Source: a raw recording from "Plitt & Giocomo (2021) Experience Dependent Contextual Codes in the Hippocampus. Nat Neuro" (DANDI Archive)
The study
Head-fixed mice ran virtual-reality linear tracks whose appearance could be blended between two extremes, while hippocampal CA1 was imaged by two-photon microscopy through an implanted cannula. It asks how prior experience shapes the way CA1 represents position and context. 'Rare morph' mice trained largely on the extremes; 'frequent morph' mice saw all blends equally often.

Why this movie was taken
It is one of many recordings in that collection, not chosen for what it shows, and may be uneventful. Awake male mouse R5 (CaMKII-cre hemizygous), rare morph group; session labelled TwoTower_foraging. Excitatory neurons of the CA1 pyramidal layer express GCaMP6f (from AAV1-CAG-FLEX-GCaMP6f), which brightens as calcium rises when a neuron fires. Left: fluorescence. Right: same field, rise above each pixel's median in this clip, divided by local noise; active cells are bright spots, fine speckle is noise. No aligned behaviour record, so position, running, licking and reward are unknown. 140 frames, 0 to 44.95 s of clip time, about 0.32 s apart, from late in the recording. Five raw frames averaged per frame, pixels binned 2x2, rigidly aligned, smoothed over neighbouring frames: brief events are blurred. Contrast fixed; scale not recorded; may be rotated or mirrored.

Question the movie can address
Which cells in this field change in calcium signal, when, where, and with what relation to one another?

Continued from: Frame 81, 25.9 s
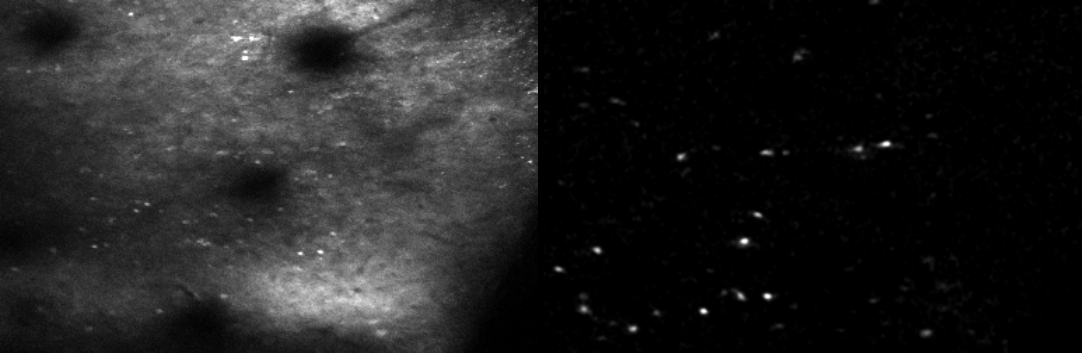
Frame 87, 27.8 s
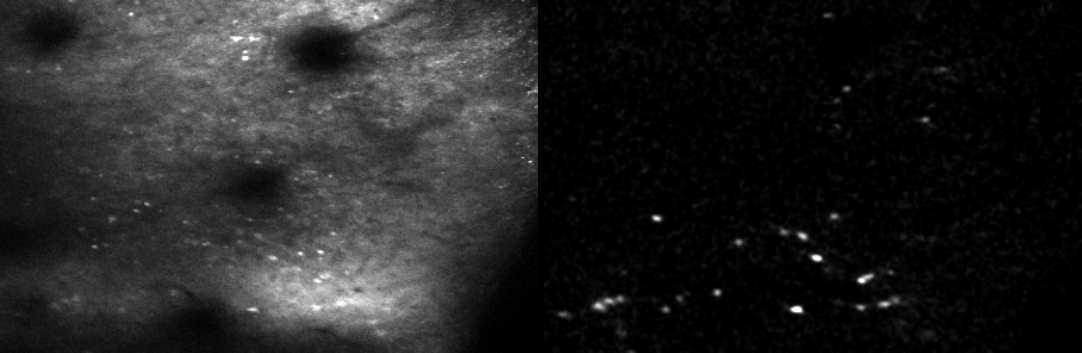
CA1 moves its activity into the lower part of the field as most upper neurons fall quiet. The right-of-centre pair and the cell below the mid-field vessel fade between 26.2 and 26.8 s, as expected when firing stops and calcium is cleared. A bottom-middle neuron goes from faint at 26.2 s to very bright by 26.8 s and stays so through 27.8 s, also in raw fluorescence, so it probably kept spiking.

To its right, neurons along an oblique line come on in rough order: one at 26.5 s, its neighbour by 27.2 s, a third at 27.5 s, with two farther along strengthening by 27.8 s as the first fades. A second-long progression is too slow for a spike travelling along one cell, and in other work neighbouring CA1 cells show no ordering by place field (PMC12933062), so this is probably separate inputs or chance. A lower-left cluster also strengthens. The diffuse signal rises about 3% by 27.8 s, probably because neuropil activity grows with the cells.

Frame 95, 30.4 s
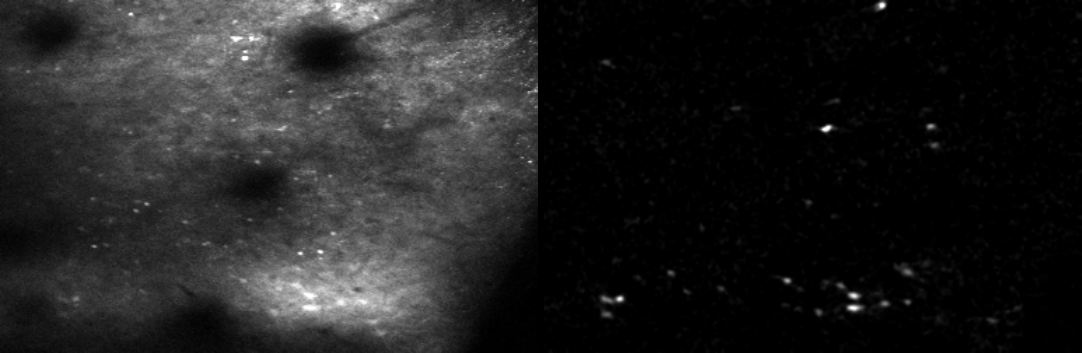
CA1 recruits a few strong neurons, adds almost no new ones for about a second, then builds another group. One right-of-centre cell jumps from faint at 27.8 s to bright at 28.1 s and is stronger by 28.8 s, also in raw fluorescence, suggesting a strong burst. Its thin oblique extension may be a dendrite. Two cells above the oblique line brighten by 28.8 s, and a lower-left pair strengthens while the bottom-middle cell fades, its prolonged firing probably over.

From 28.8 to 29.8 s, the cells along and above the line dim in place and the number of active sites falls to about eight. The right-of-centre cell and lower-left pair weaken only a little, so they probably keep spiking. Loss without replacement fits calcium clearance during a lull in shared drive, but the cells that persist argue against general suppression.

By 30.1 s a faint neighbour left of the right-of-centre cell has become bright, as has an upper-edge cell. A lower-middle cluster then strengthens through 30.4 s. The line's activity has not repeated in order, so it remains unsupported as a sequence.

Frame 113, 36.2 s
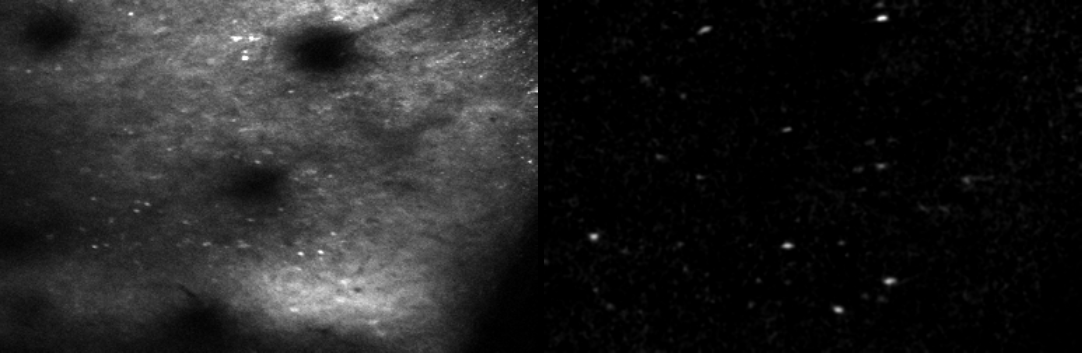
CA1 replaces its lower-middle group every second or so, then narrows to a few longer-active pyramidal neurons. The strong right-of-centre cell and lower-left pair are lost by 31.4 s as different lower-middle neurons brighten, including one that was faint at 30.4 s. To their right, one cell is very bright from 30.7 to 31.4 s, with short fine branches around it at first, probably calcium filling its proximal dendrites during a strong burst. By 32.3 s those have faded too, and a scattered set has come on higher up, near and above the mid-field vessel. Most of it is gone by 33.3 s, consistent with short bursts followed by calcium clearance.

From 34.3 s fewer cells are active. One lower-middle neuron is faint at 33.3 s, bright at 34.3 and 35.2 s, and weaker by 36.2 s. Another below it has a similar course, peaking near 35.2 s. Two seconds or more of high signal probably needs repeated spikes. Other neurons begin as these decline, so this is sparser recruitment rather than a full pause. Inhibition or weaker shared drive could cause it, as could a change in the animal's position or behaviour. No dense spray appears despite the reduced activity, which weakens its link to population quieting.

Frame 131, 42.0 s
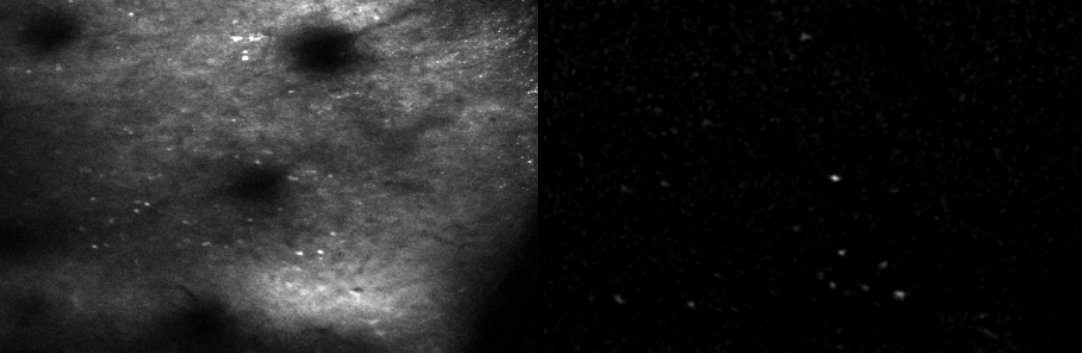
CA1 passes from near-quiet through two broad recruitments, then collapses again within a second. One lower-middle neuron fires strongly at 37.2 s while few others do; it shows in raw fluorescence and fades through 39.1 s. By 38.2 s many scattered cells are active, including a very bright one to the right of the large vessel and a loose row above the mid-field vessel. In that row one cell stays bright to 39.1 s as its immediate neighbour appears, and by 40.1 s the neighbour dominates, another handover that fits separate tuning or local inhibition.

A wedge-shaped cell on the left side of the large vessel, lying higher than the one active near 18 s and so a different neuron, is bright at 39.1 s, weaker at 40.1 s and strong at 41.1 s, suggesting repeated bursts. A left-of-centre neuron, also clear in raw fluorescence, and another below it stay bright from 40.1 to 41.1 s, outlasting the row.

At 41.1 s lower neurons join broadly, yet by 42.0 s most are lost while one right-of-centre cell, brightest at 41.7 s, remains. Lost shared drive or inhibition could explain this. Inactive structures blur slightly from 39.5 to 40.7 s but are sharp again during the collapse, so focus does not account for it.

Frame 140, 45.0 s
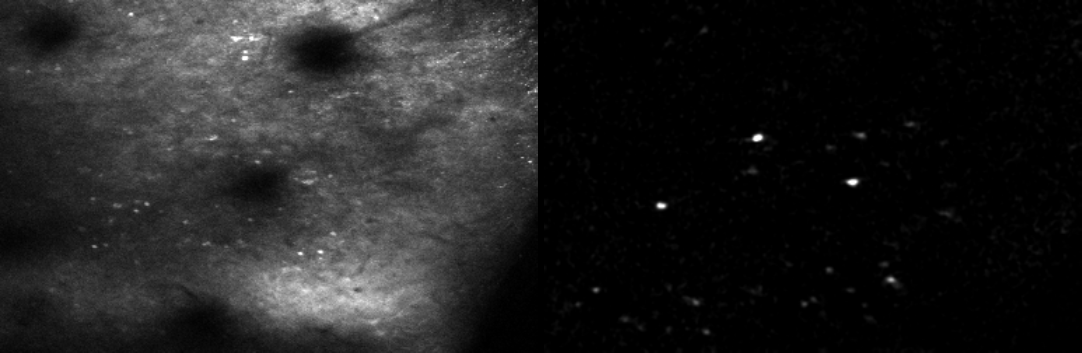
CA1 falls almost completely silent at 42.4 s, then rebounds and reactivates part of the set that opened the clip, in the same order. Scattered cells emerge faintly at 42.7 s and strengthen together by 43.0 s, consistent with shared excitation or eased inhibition. Among them are a cell near the bottom left, the central cell and one left of the mid-field vessel, all active in the first 1.3 s. Most upper cells dim by 44.0 s, while the one left of the vessel lasts longer.

Three neurons then dominate. The one right of the mid-field vessel is bright by 44.0 s, beside where a neighbour had fired at 42.0 s and faded. The cell above the vessel goes from faint at 44.0 s to very bright by 44.6 s, as a left-of-centre cell also switches on. The first and last of these also followed the opening cells, near 2 s, so the order recurs about 42 s later, with other cells not repeating. Place cells would do this if the mouse came back to the same stretch of track; replay-like sequences run much faster. In another recording from this mouse, weaker repeats fell at matching parts of successive laps. Without position data here, place coding remains probable rather than shown.

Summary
CA1 pyramidal neurons fire sparsely: excitatory input drives a few while inhibition keeps most quiet. GCaMP6f reports each burst as a quick rise, then a fade over about a second as calcium is cleared. From 0 to 6 s, small scattered groups replaced one another. Recruitment then broadened, peaking at about 30 active sites near 10.7 s and again near 13.3, 15.5 and 18.8 s, each set decaying unevenly into a partly new one. The population fell nearly silent around 20.4 to 20.7 s, and many cells returned together by 21.7 s. At 25.9 s new cells started before old ones had faded; by 27.8 s activity had shifted to lower neurons. After a lull near 29.8 s and sparse firing from 34 to 37 s, broad recruitment at 38 to 41 s ended in near-complete silence at 42.4 s. The rebound at 43.0 s brought back several cells from the first 3 s in their original order. Swings in the number of active cells exceed what independently timed cells would give, so shared drive and changing inhibition probably shape them, while differing durations point to cell-specific inputs. The diffuse signal often rises by a few percent with broad recruitment, probably because neuropil activity rises too.

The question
Largely answered. Of about 240 sites that brightened strongly, most did so in one episode; about a fifth came back more than 3 s later, such as the cell right of the mid-field vessel. Relations are mixed. Three packed cells rose and fell together (14.9 to 16.5 s), whereas some lower-middle neighbours alternated (22.0 to 22.6 s); over the whole clip, neighbours were hardly more or less related than distant pairs once touching sites are set aside. No travelling wave appeared. One ordered set did repeat: three cells active at 0 to 1.3 s and two that followed near 2 s came on again at 43 to 44.6 s, about 42 s later. Exact onsets and spike counts are blurred by averaging, and some sites may be dendrites. Without behaviour, the movie cannot link any cell to position or context.

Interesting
1. The repeat after 42 s is far stronger than shuffled timing gives, and runs at the same pace. Place cells on a second pass through the same stretch of track are the likeliest cause. I am confident of the repeat, less so of its cause, because it happened once; aligned position, or a longer clip with many passes, would settle it.

2. Dense dendrite-like sprays lit up at the lower right edge near 17.5, 19.7 and 23.6 s, each around its own compact site that outlasted it, after a finer tree at 15.8 s. Neighbouring neurons probably filled soma and dendrites with calcium in turn, as in strong bursts or plateau potentials. Differing trees and steady focus make depth movement unlikely. Confidence is moderate; fast volumetric imaging with a calcium-independent red label would test it.

3. Many distant cells rose within about a second and were then lost quickly, most strikingly around 20.4 to 21.7 s and 42.4 to 43.0 s. Inactive structures stayed sharp, so network states set by shared drive and inhibition are likelier than focus loss. Interneuron imaging and field recordings with running speed would test the cause.

4. Several somata beside the large vessel stay bright without matching transients. They may overexpress GCaMP6f, have indicator-filled nuclei or hold high resting calcium. Some sit at the display's ceiling, so their steadiness rests on the baseline-subtracted view.

